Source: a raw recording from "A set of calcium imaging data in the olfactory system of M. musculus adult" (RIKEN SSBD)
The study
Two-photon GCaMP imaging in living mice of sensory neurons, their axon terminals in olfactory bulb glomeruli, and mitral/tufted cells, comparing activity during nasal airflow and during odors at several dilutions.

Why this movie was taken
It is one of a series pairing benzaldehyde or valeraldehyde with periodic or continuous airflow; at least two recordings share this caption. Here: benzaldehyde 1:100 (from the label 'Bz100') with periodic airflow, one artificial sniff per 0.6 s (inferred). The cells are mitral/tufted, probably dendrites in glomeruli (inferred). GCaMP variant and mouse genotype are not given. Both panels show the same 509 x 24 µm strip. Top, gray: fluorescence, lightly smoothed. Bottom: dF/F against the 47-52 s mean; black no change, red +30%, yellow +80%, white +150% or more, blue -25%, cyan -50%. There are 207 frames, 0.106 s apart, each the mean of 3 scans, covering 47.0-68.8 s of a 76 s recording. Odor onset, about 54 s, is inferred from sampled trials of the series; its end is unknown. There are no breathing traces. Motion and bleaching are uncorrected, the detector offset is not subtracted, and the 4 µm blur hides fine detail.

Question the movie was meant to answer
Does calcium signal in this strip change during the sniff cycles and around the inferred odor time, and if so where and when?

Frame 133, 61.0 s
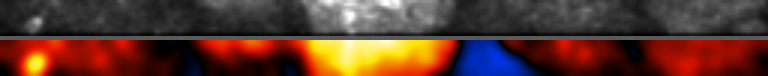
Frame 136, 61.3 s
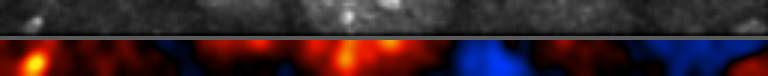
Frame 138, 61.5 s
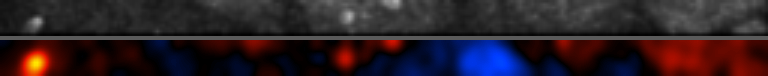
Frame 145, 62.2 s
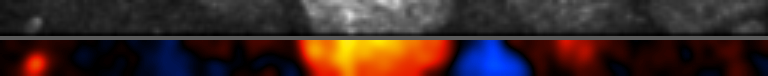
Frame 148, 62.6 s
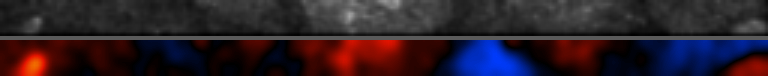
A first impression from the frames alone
After odor, two touching territories keep opposite calcium offsets across one sharp border. Seen: from 60.7 s the small tuft stays below its pre-odor mean (about -20%, easing later). The territory just across the oblique border stays above its own mean, roughly +5 to +15%, in nearly every sampled frame to 68.1 s. The notes follow this territory's weak late-phase odor response but not its raised level after odor. During odor its peaks had been shrinking toward its mean, so the later elevation is not simply a leftover of that response. Inference: release from odor-recruited inhibition, tonic residual input, or disinhibition from the silenced neighbor could raise it. The small tuft's abrupt fall at odor offset is too fast for slow drift, but drift could add to the territory's slow change.

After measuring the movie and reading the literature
Neighboring smell-map units part ways after odor stops
After benzaldehyde ends, one small patch of the mouse olfactory bulb drops up to about 40 percent below its resting calcium signal while the patch touching it stays about 10 to 15 percent above, in both periodic-airflow trials; valeraldehyde leaves no such lasting rise in three trials, and the cause is untested.

What cannot be tested comes first: there is no depth stack, sniff or odor trace, receptor-axon or glutamate recording, or block of inhibition, so cause is inferred throughout. The evidence is one pair of territories in six trials, apparently from one animal.

The opposite calcium levels are real in 2 of 2 steady benzaldehyde trials. In 147 the small tuft falls to about -39% and is still at -17% at 68 s; the territory across the oblique border goes from +19 to +10%. The change takes about 20 µm and follows the tuft outline. In 146, whose odor ended half a second later, both follow the later timing, and the map of the rise agrees (r=0.84). Continuous-air trial 144 agrees in sign, but it moved about 3 px and its map matches poorly (r=0.29 and 0.22).

The reader's reasoning needs correction. Late in the odor this territory was still 10-20% above its mean on average; only its troughs had reached baseline. Two things follow odor end. First, its troughs fill for one sniff, lifting that sniff above the late-odor average in 6 of 6 trials, although over three sniffs only 146 of the three benzaldehyde trials passes a test. Second, in 147 and 146 a tail remains, slightly below the late-odor average and spatially similar to it (r=0.74 and 0.58 with independent baselines). This looks mainly like a leftover of the odor response. Against that, the tail in 144 rises and exceeds the late-odor level, perhaps through motion.

With valeraldehyde the lasting rise is absent in 3 of 3 trials. In two, the tuft is suppressed near -20% while the neighbor is at +4 and -5% (62.4-65 s). A silent neighbor is therefore not sufficient, provided territories were matched correctly across odors.

Averaging three scans and light smoothing blur fine detail and timing below 0.1 s, but cannot create opposite signs across a border. The color scale is not responsible, because linearised gray data show the effect. The 21.8 s excerpt hides recovery and any slower trend. Focus change could produce part of it: a dot dims in 147, but holds in 146.

Lifted inhibition would explain the filled troughs, but so would the end of phasic input seen through slow GCaMP. Odor-specific post-odor suppression and activity of mitral/tufted glomeruli are published (PMC13066794), as is slowly returning glutamate input (PMC8059884). What remains new is the example itself. The probable source paper could not be read, and may plot these trials.

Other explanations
1. Disinhibition by the silenced small tuft (reader's neighbor option), 7%. For: B and tuft weakly anticorrelated after odor in 147/146 (r=-0.41, -0.32), but +0.42 in 144 and -0.67, -0.56, -0.01 in 150/151/149; slow opposite trends give such values. Against: in 150/151 the tuft is at -19 to -21% at 62.4-65 s while B is +4 and -5%. In 144 the tuft nearly recovers while B stays at +10% (moving trial). Caveat: territories are matched across odors by position.

2. Release or rebound from wider odor-recruited inhibition as cause of the whole tail, 15%. For: troughs fill at odor end in all 6 trials. Against: the filling is brief, B is net excited during odor, and a rebound over 8 s is long. No test separates this from loss of phasic input.

3. Focus or lateral drift as main cause of the tail, 15%; probable contributor in 147 and especially 144. For: shift after offset, dot dimming in 147, hot spots look like structures, weak map agreement with 144. Against: stable dot in 146 with the same map; septum and end tuft fall; sham maps differ; valeraldehyde lacks it. Odor-locked brain movement repeating between trials is not excluded.

4. Bleaching, baseline choice or display scaling, 3%. Bleaching would lower B; pre-odor slopes are zero to negative; linearised gray data show the effect.

5. Blood flow or intrinsic signal: not testable; the sharp border argues against it.

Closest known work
NEAREST OPENED: PMC13066794 (passages), post-odor dynamics in mice and locusts. Same: two-photon GCaMP of mitral/tufted dendrites in glomeruli; ON-responding units suppressed after offset, others active, odor-specific for seconds; release of odor-evoked inhibition proposed. Different: population vectors over hundreds of glomeruli; here two touching territories, artificial sniffs resolved, and B is raised both during and after odor rather than inverted.
What is left as new: only the example itself, an opposite pair across one border with a one-sniff trough filling at odor end.

PMC8059884 (opened). Same: glomerulus- and odor-dependent 'prolonged increases that returned slowly to baseline after odorant offset', and suppressive components. Different: glutamate input; no touching opposite pair.

PMC6597857 (opened, passages): artificial inhalation, suppression in mitral/tufted cells; post-offset state not seen in passages read.
PMC3610170 (opened, passages): apparent offset responses from sniff bursts in awake mice; here sniffs are imposed.
PMC11908152 (opened, passages): glomerular suppression with concentration.
PMC3578271 (abstract only): juxtaglomerular neurons coding offset.
Patterson et al. 2013, PMC3761593: not openable. Matsumoto et al. 2009: reference only.

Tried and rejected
Neighbor disinhibition as sufficient cause: tuft silence and B elevation dissociate across odors.
Motion as sole cause: effect survives registration and 146 has a stable landmark.
Global drift or bleaching: septum and end tuft go the other way.
Hot spots only: least-rising half of B is still up.
My first map correlations shared a baseline; replaced by split-baseline values, all lower.
The three-sniff bump test failed in 2 of 3 trials; the claim is narrowed to the first sniff.
Automatic onset detection failed for 146 (53.45 s; traces show about 55.1 s), and the offset detector was late for 150 and 149; a check uses fixed times for valeraldehyde.
Valeraldehyde ROIs placed by eye; image alignment gave r only 0.72-0.77. Shifts of -10, -14, -18 px and a +4 px vertical shift change B by at most a few points, but territory identity across odors stays inferred.
Long-window sniff-phase fits were not used as a main result.
Not possible here: depth-corrected imaging, receptor-axon or glutamate signals, sniff trace, inhibition block, full 76 s trace.

